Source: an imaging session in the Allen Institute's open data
# During a visual task, VIP cells track the picture while the mouse runs and fall quiet when it stands still

The mouse in this session switched between two ways of spending its time. For minutes it stood nearly still and reported changes in a stream of pictures. Then for minutes it ran and let most changes pass. The VIP interneurons of its primary visual cortex were almost silent while it stood still, although that was when it performed best, and active while it ran.

Their activity during running depended strongly on vision. One familiar picture held the population at about five times the level of another, for as long as that picture kept repeating, and the difference filled the blank gaps between flashes. Missing flashes added a rise on top of this level, and so did eye movements in one direction. These cells are often described as reporters of arousal. Here they followed the animal's state, but what was on the screen helped to decide how active they were.

## The cells and the experiment

VIP cells are inhibitory neurons named after the vasoactive intestinal peptide they make. Other work shows that they mainly inhibit somatostatin interneurons, which in turn inhibit the dendrites of pyramidal cells. Active VIP cells can therefore free pyramidal cells from inhibition. Somatostatin cells also inhibit VIP cells, so the two classes compete. Locomotion activates VIP cells, whereas high-contrast patterns tend to suppress them (Dipoppa et al., Neuron, 2018; Millman et al., eLife, 2020).

This Allen Institute session followed 33 labelled structures in layer 2/3, 175 µm deep, in a 160-day-old female mouse. All are called VIP cells here, although about a third look like clumps of dendrites or axons rather than cell bodies. The effects of state, pictures, omissions and eye movements held without those.

For an hour, a natural picture flashed for 250 ms every 750 ms, with grey in between. It repeated for about ten seconds and then changed to another of eight pictures. Licking after a change earned water, and licking too early postponed the change. About 4% of flashes were omitted. The mouse had seen these pictures in 15 earlier sessions and omissions in two. Five minutes of grey screen came before and after the task, followed by ten showings of a 30-second film.

Activity is given as ΔF/F, the fractional rise of a calcium indicator above its resting brightness, or as the rate of detected calcium events per cell, which are not single spikes. A trace of screen light reached the microscope and confirmed the stimulus timing to about 30 ms. Subtracting the glow of the tissue around each cell removed it. All measurements below come from this one mouse on one day.

## The population goes quiet when the mouse stands still

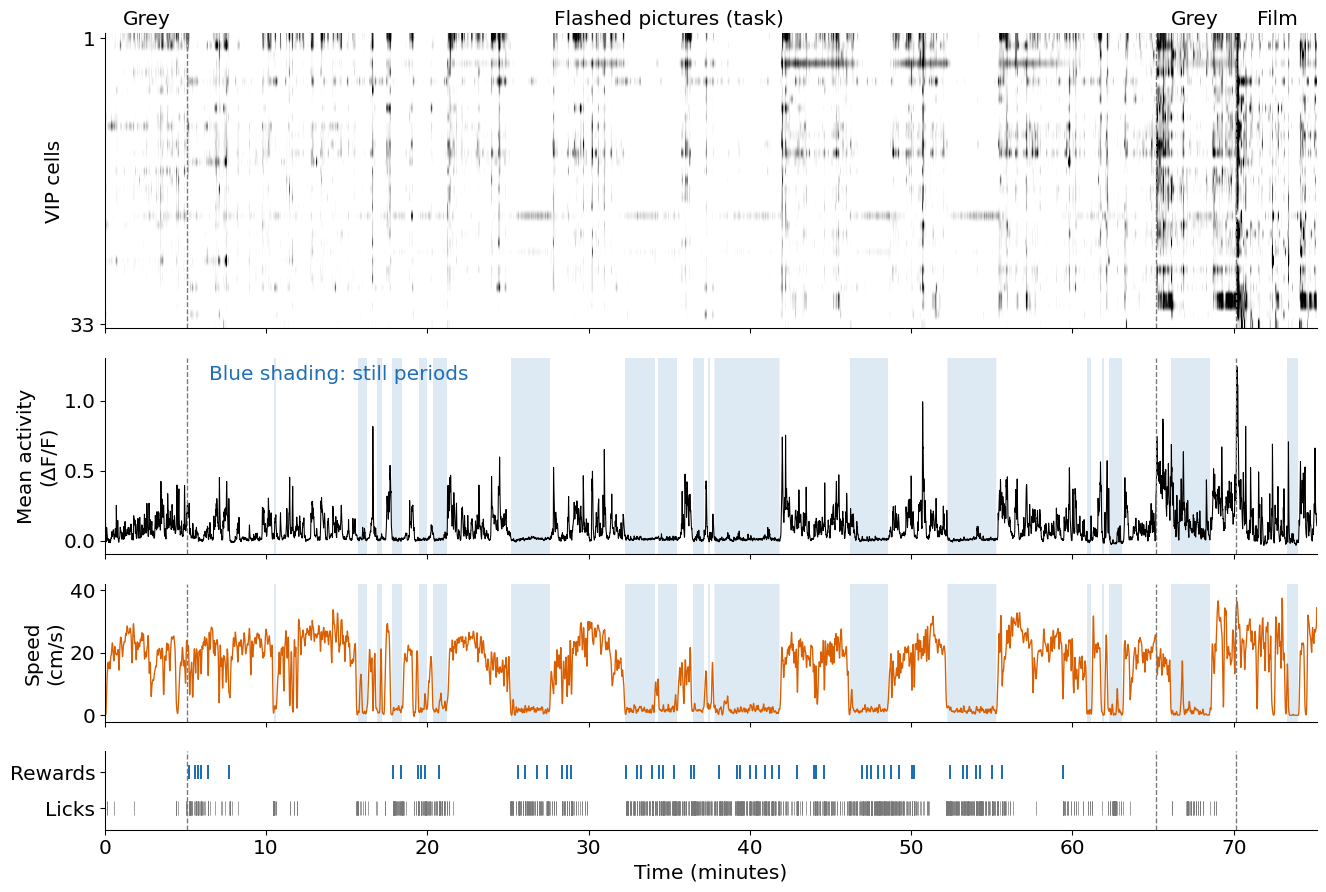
*The whole session. Each row at the top is one cell, scaled to its own peak, with darker meaning more active. The one row that darkens in still periods shows a slow shift in brightness without extra calcium events.*

Running periods, averaging 20 cm/s, filled 61% of the task. Still periods, with only small shuffles of the wheel, filled 33%. When still, the mouse licked after 68% of changes, against 27% of repeated pictures at the same delay since its last lick. Even then it was impulsive, licking too early on 77% of trials. When running, it licked after 7% of changes and 6% of repeats, no better than chance.

VIP cells averaged 9.1 events per minute during running and 0.6 during stillness. One cell supplied half of the running events, and the median cell went from 4.0 to 0.15. All 33 differed in this direction, and the gap remained elevenfold without the most active cell. Mean ΔF/F fell from 0.110 to 0.016. Even water did not rouse the quiet population: 36 rewards in still periods changed ΔF/F by only 0.002. The 19 rewards in running periods, when the mouse paused to drink, were followed by a fall of 0.05.

The cells followed the prolonged state more than the movement of the legs. Within running periods, activity stayed near 0.11 at all speeds from 5 to 30 cm/s, and brief unrewarded halts did not reliably lower it. The pupil was 12% narrower during stillness, but at matched pupil size the two states still differed about fivefold. Licking does not explain the silence, since running periods with licking had somewhat more activity than those without.

A slow modulatory input, such as the acetylcholine known to excite VIP cells, could produce this switch, although none was measured. The session does show that a mouse can detect changes in familiar pictures with very little calcium activity in this patch of VIP cells. It does not show that their silence helps, or that performing causes it, because stillness and better performance came together.

## Each picture sets a level that outlasts the flash

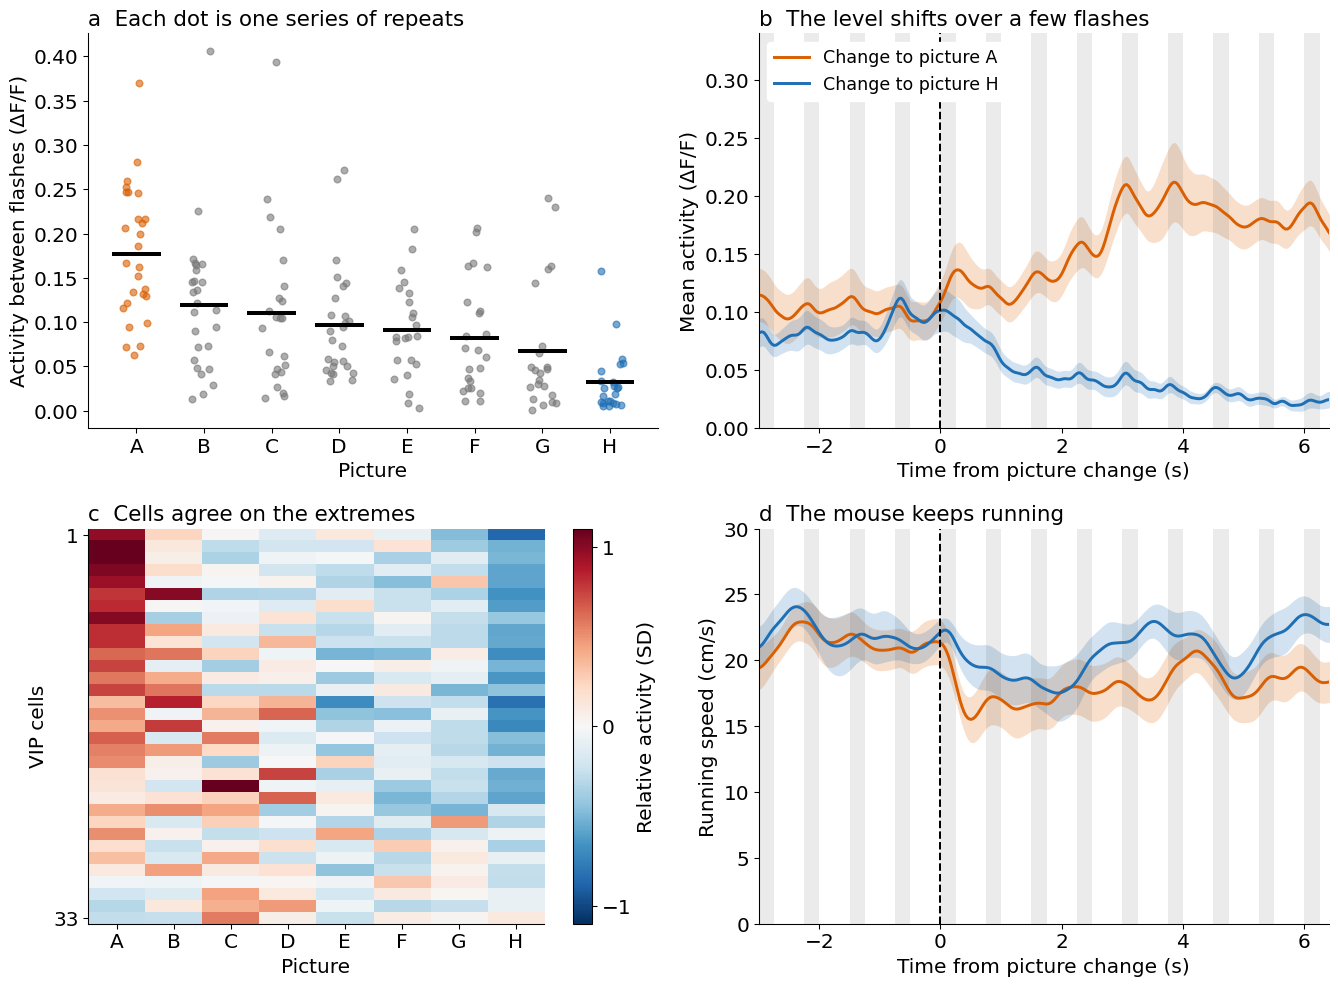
*Running periods only. Pictures are lettered from most to least activity. Here and below, grey bars mark flashes and bands show standard errors.*

In the grey gaps between flashes, the population averaged 0.177 ΔF/F when picture A was repeating and 0.033 when picture H was. Event rates were 16.6 and 1.8 per minute. Picture H thus pushed the cells of a running mouse most of the way down to their level in a still one. By comparison, each flash briefly cut the event rate by about a third, which the slow calcium signal smoothed into a ripple of only 0.016.

Across 193 series of repeats, picture identity accounted for 26% of the variance in activity, against 4% with shuffled labels. A came first and H last in both halves of the data, and whether or not the running mouse was trying for water. It ran at similar speeds for the two, 19 and 21 cm/s. Allowing for speed, pupil, gaze, licking, brain motion and time in the session barely altered the levels, to 0.171 and 0.037. The effect also held among the 14 cells whose signals stood out most from the surrounding tissue.

The level moved over several flashes. After a change to H, activity halved by the gap following the second flash and then kept sinking. After a change to A, it took about three seconds to reach its plateau. The slow calcium signal contributes to this lag.

Of the 33 cells, 26 distinguished the pictures. Among these, 21 were least active with H and 16 most active with A. The six middle pictures differed little in overall level, but they recruited different mixtures of cells. The pattern across cells during the gaps identified the picture in 56% of held-out series, where chance is 12.5%. Overall level alone gave 22%. In still periods the picture effect was faint, and B ranked above A.

A possible mechanism is that each picture drives the local pyramidal and somatostatin cells to a different degree. A picture with strong contrast over this patch's part of the visual field would recruit much inhibition, from which VIP cells could not recover in half a second. Picture A may also excite them, since it held them above their level on the grey screen before the task. These are guesses, since neither the pictures nor the other cell types were available to examine. If they are right, the picture just seen sets how much disinhibition greets the next one.

## A missing flash adds a similar rise whatever the picture

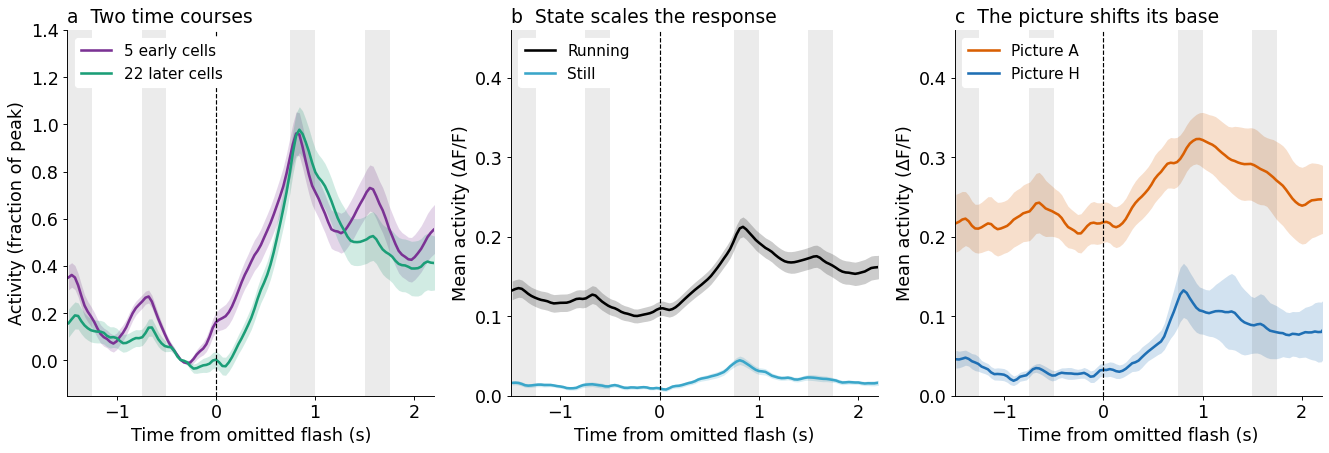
*Responses to an omitted flash, which was due at the dashed line. Panel c shows running periods only.*

VIP cells are known to ramp up when a familiar picture is omitted (Garrett et al., eLife, 2020), and 27 of the 33 did so here. Activity climbed through the lengthened gap and peaked 0.84 seconds after the missing flash, about 90 ms into the next real one. The rise remained on trials without licks or eye movements.

The cells joined at different times. Five that ramped clearly in ordinary gaps simply continued when the flash failed to come, reaching a quarter of their peak 0.19 seconds after it was due. The other 22 reached that point at a median of 0.45 seconds. These may be the ends of a continuum. Either way, a longer gap recruits more cells as well as more activity.

The response tripled with running, from 0.025 ΔF/F over 48 omissions in still periods to 0.075 over 110 in running periods. The picture shifted its starting point without detectably changing its size. With A, the cells began at 0.22 and gained 0.074. With H, they began at 0.03 and gained 0.068. These estimates rest on 19 and 12 omissions and are uncertain by about 0.04 to 0.05, but the eight pictures together gave no hint of a difference either. This agrees with reports that the VIP omission signal does not specify which picture is missing (Najafi et al., iScience, 2025). The level beneath that signal does depend on the picture.

Picture changes, the events that could earn water, had much less effect on average. On 125 changes that the running mouse let pass, the cells gave a marginal blip of 0.007 and then dipped by about 14%. The dip was unreliable on trials where the mouse did not slow.

Recovery from inhibition after each flash could produce the ramp without any prediction. Electrical recordings in this task likewise find that cortical firing ramps straight through the moment of omission (Nitzan and Buzsáki, Science Advances, 2025). On the simplest version of that account, the most suppressive picture should leave the most to recover from. Its omission gave no larger rise, although so few trials could hide a moderate difference.

## When the flashes end, activity rises fivefold

At the end of the task the screen stayed grey, and activity climbed as if an omission were running its course. It went from 0.087 in the last 50 seconds of flashes to 0.443 in the first 50 seconds of grey, increasing in 32 of 33 cells. No equally long stretch of the task had exceeded 0.23. The mouse ran slightly slower, its pupil was unchanged, and the step took only a few seconds, too fast for drift in focus.

Stillness now failed to silence the cells. On this grey screen they produced 9.1 events per minute in the still mouse, as many as they had in the running mouse during the task. Yet when the mouse stopped during the film, with no task and no licking, they fell within ten seconds to 1.0 per minute. That was a single stop of about 40 seconds. It suggests that near silence comes from stillness in front of a patterned screen and does not need the task.

Grey alone does not explain the high activity. Before the task, running in front of the same screen gave only 0.088, against 0.330 afterwards. The pupil was 18% narrower in the earlier period, and activity was also lower early in the task than later, so arousal or slow drift may account for part of this. An hour of stimulation may also have left a rebound. The transition happened only once and cannot separate these possibilities.

## The cells share a preference for one direction of eye movement

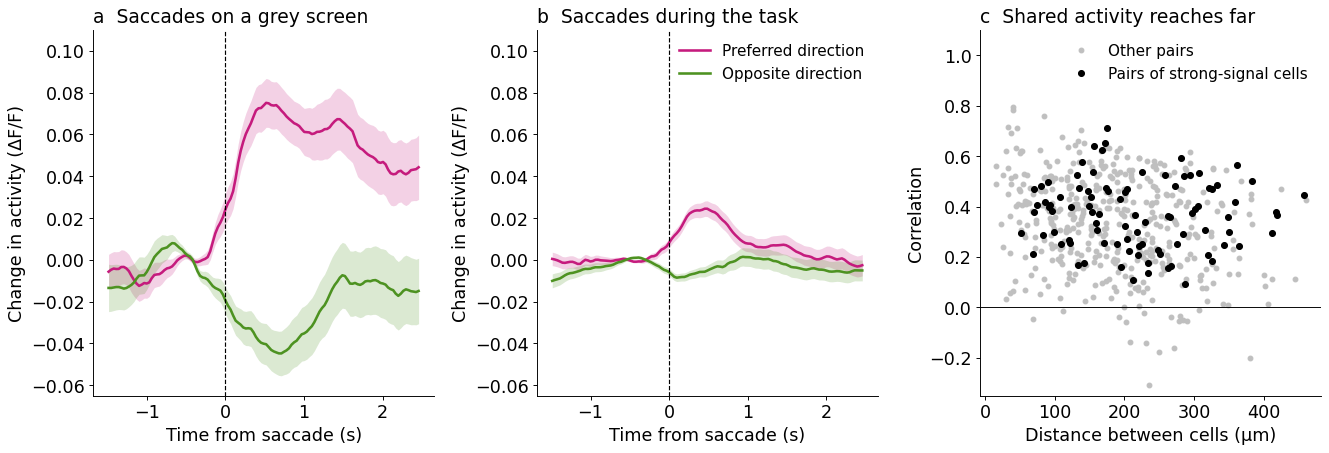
*Panels a and b show population activity around saccades. Panel c shows the correlation of every pair of cells during the task, with pairs among the 14 clearest cells in black.*

The mouse made about 1,200 saccades, or rapid eye movements. On the grey screen, saccades in one horizontal direction raised VIP activity by 0.069, about as much as an omission. Saccades in the other direction lowered it by 0.038. During the task the effects were smaller, a rise of 0.023 and almost no fall. Across the session, 22 cells significantly preferred the first direction and none preferred the second. The difference was not reliable in still periods.

The eyes did not move alone. Saccades in the preferred direction tended to accompany a slowing of the run, and the two directions came with opposite shifts of the brain, of about 0.6 µm. However, slowing without a saccade slightly lowered activity, and allowing for speed and brain motion left the difference between directions almost unchanged. Activity began to diverge in the 0.2 seconds before the eye moved, when these other movements were already under way. This early start, and the effect on a blank screen, argue against image motion on the retina as the sole cause.

Mouse visual cortex is known to receive a direction-specific, non-visual saccade signal from the pulvinar nucleus of the thalamus (Miura and Scanziani, Nature, 2022). That input is a plausible source. An attempted head turn or postural shift accompanying the saccade would fit equally well.

## Much of the shared activity has no visible cause

The cells rose and fell together. Measured flash by flash, the average pair had a correlation of 0.34, against zero for traces shifted in time, and 97% of pairs were positively correlated. One common pattern carried 39% of the variance, and the next only 6%. The cells behaved as one loose group, with no sign of opposing teams.

Pictures, omissions, changes, behaviour and brain motion together predicted only 32% of the variance in the population mean on held-out stretches. Removing their effects left the average correlation at 0.30.

The clearest shared events were bursts lasting about two seconds and typically involving 19 cells. Of 51 bursts during the task, 48 came in running periods and none in still periods. A quarter followed an omission, against 5% expected by chance, and 39% followed a preferred saccade, against 12%. Another 22 bursts followed neither.

Correlation declined from 0.43 for neighbours within 60 µm to 0.30 for cells more than 250 µm apart. Much of that slope came from the clumps of dendrites or axons, some of which may be parts of a single neuron. Among the 22 likely cell bodies, correlation fell only from 0.32 to 0.27. A common input that spans the field is the simplest explanation. Mutual inhibition with somatostatin cells could amplify it, since each VIP cell that fires would weaken the inhibition on its neighbours.

## A few cells stand apart

One cell was strongly active, above 0.5 ΔF/F, for 57% of running time in the task. No other exceeded 14%. It supplied a third of the summed signal and showed the picture effect in extreme form, averaging 2.1 with A and 0.24 with H. Without it, the rest of the population still differed about fourfold between those pictures.

Four cells did the reverse and sat out the task. They produced only 0.2 to 0.6 events per minute during running and ignored omissions. During the film they produced 3 to 10 per minute, with modestly repeatable timing from one showing to the next. That was a gain of about ninefold or more, whereas the median cell gained less than threefold. They may be a kind of VIP cell that needs motion or less familiar scenes, and the flashed pictures alone would have hidden them.

The film's sudden start also evoked the largest population response of the session. It began within about 0.1 seconds and lifted activity from 0.32 to an average of 0.92 over eight seconds, while the mouse ran fast and its pupil widened. The same footage never averaged more than 0.31 in the nine later showings, which followed without a break. An abrupt visual event can therefore excite these cells strongly. Surprise is a plausible cause, since unexpected stimuli are known to recruit VIP cells (Furutachi et al., Nature, 2024), but this too was a single event.

## What this suggests about the circuit

In this mouse, the VIP population switched on and off with running and stillness over minutes of the task. The repeating picture set its level over seconds, and omissions and saccades added briefer rises. If these cells disinhibit pyramidal neurons as they do in other experiments, that disinhibition was strongest during running, after particular pictures and when the flashes stopped. It was weakest while the animal stood still in front of a patterned screen, which was also when it earned most of its water.

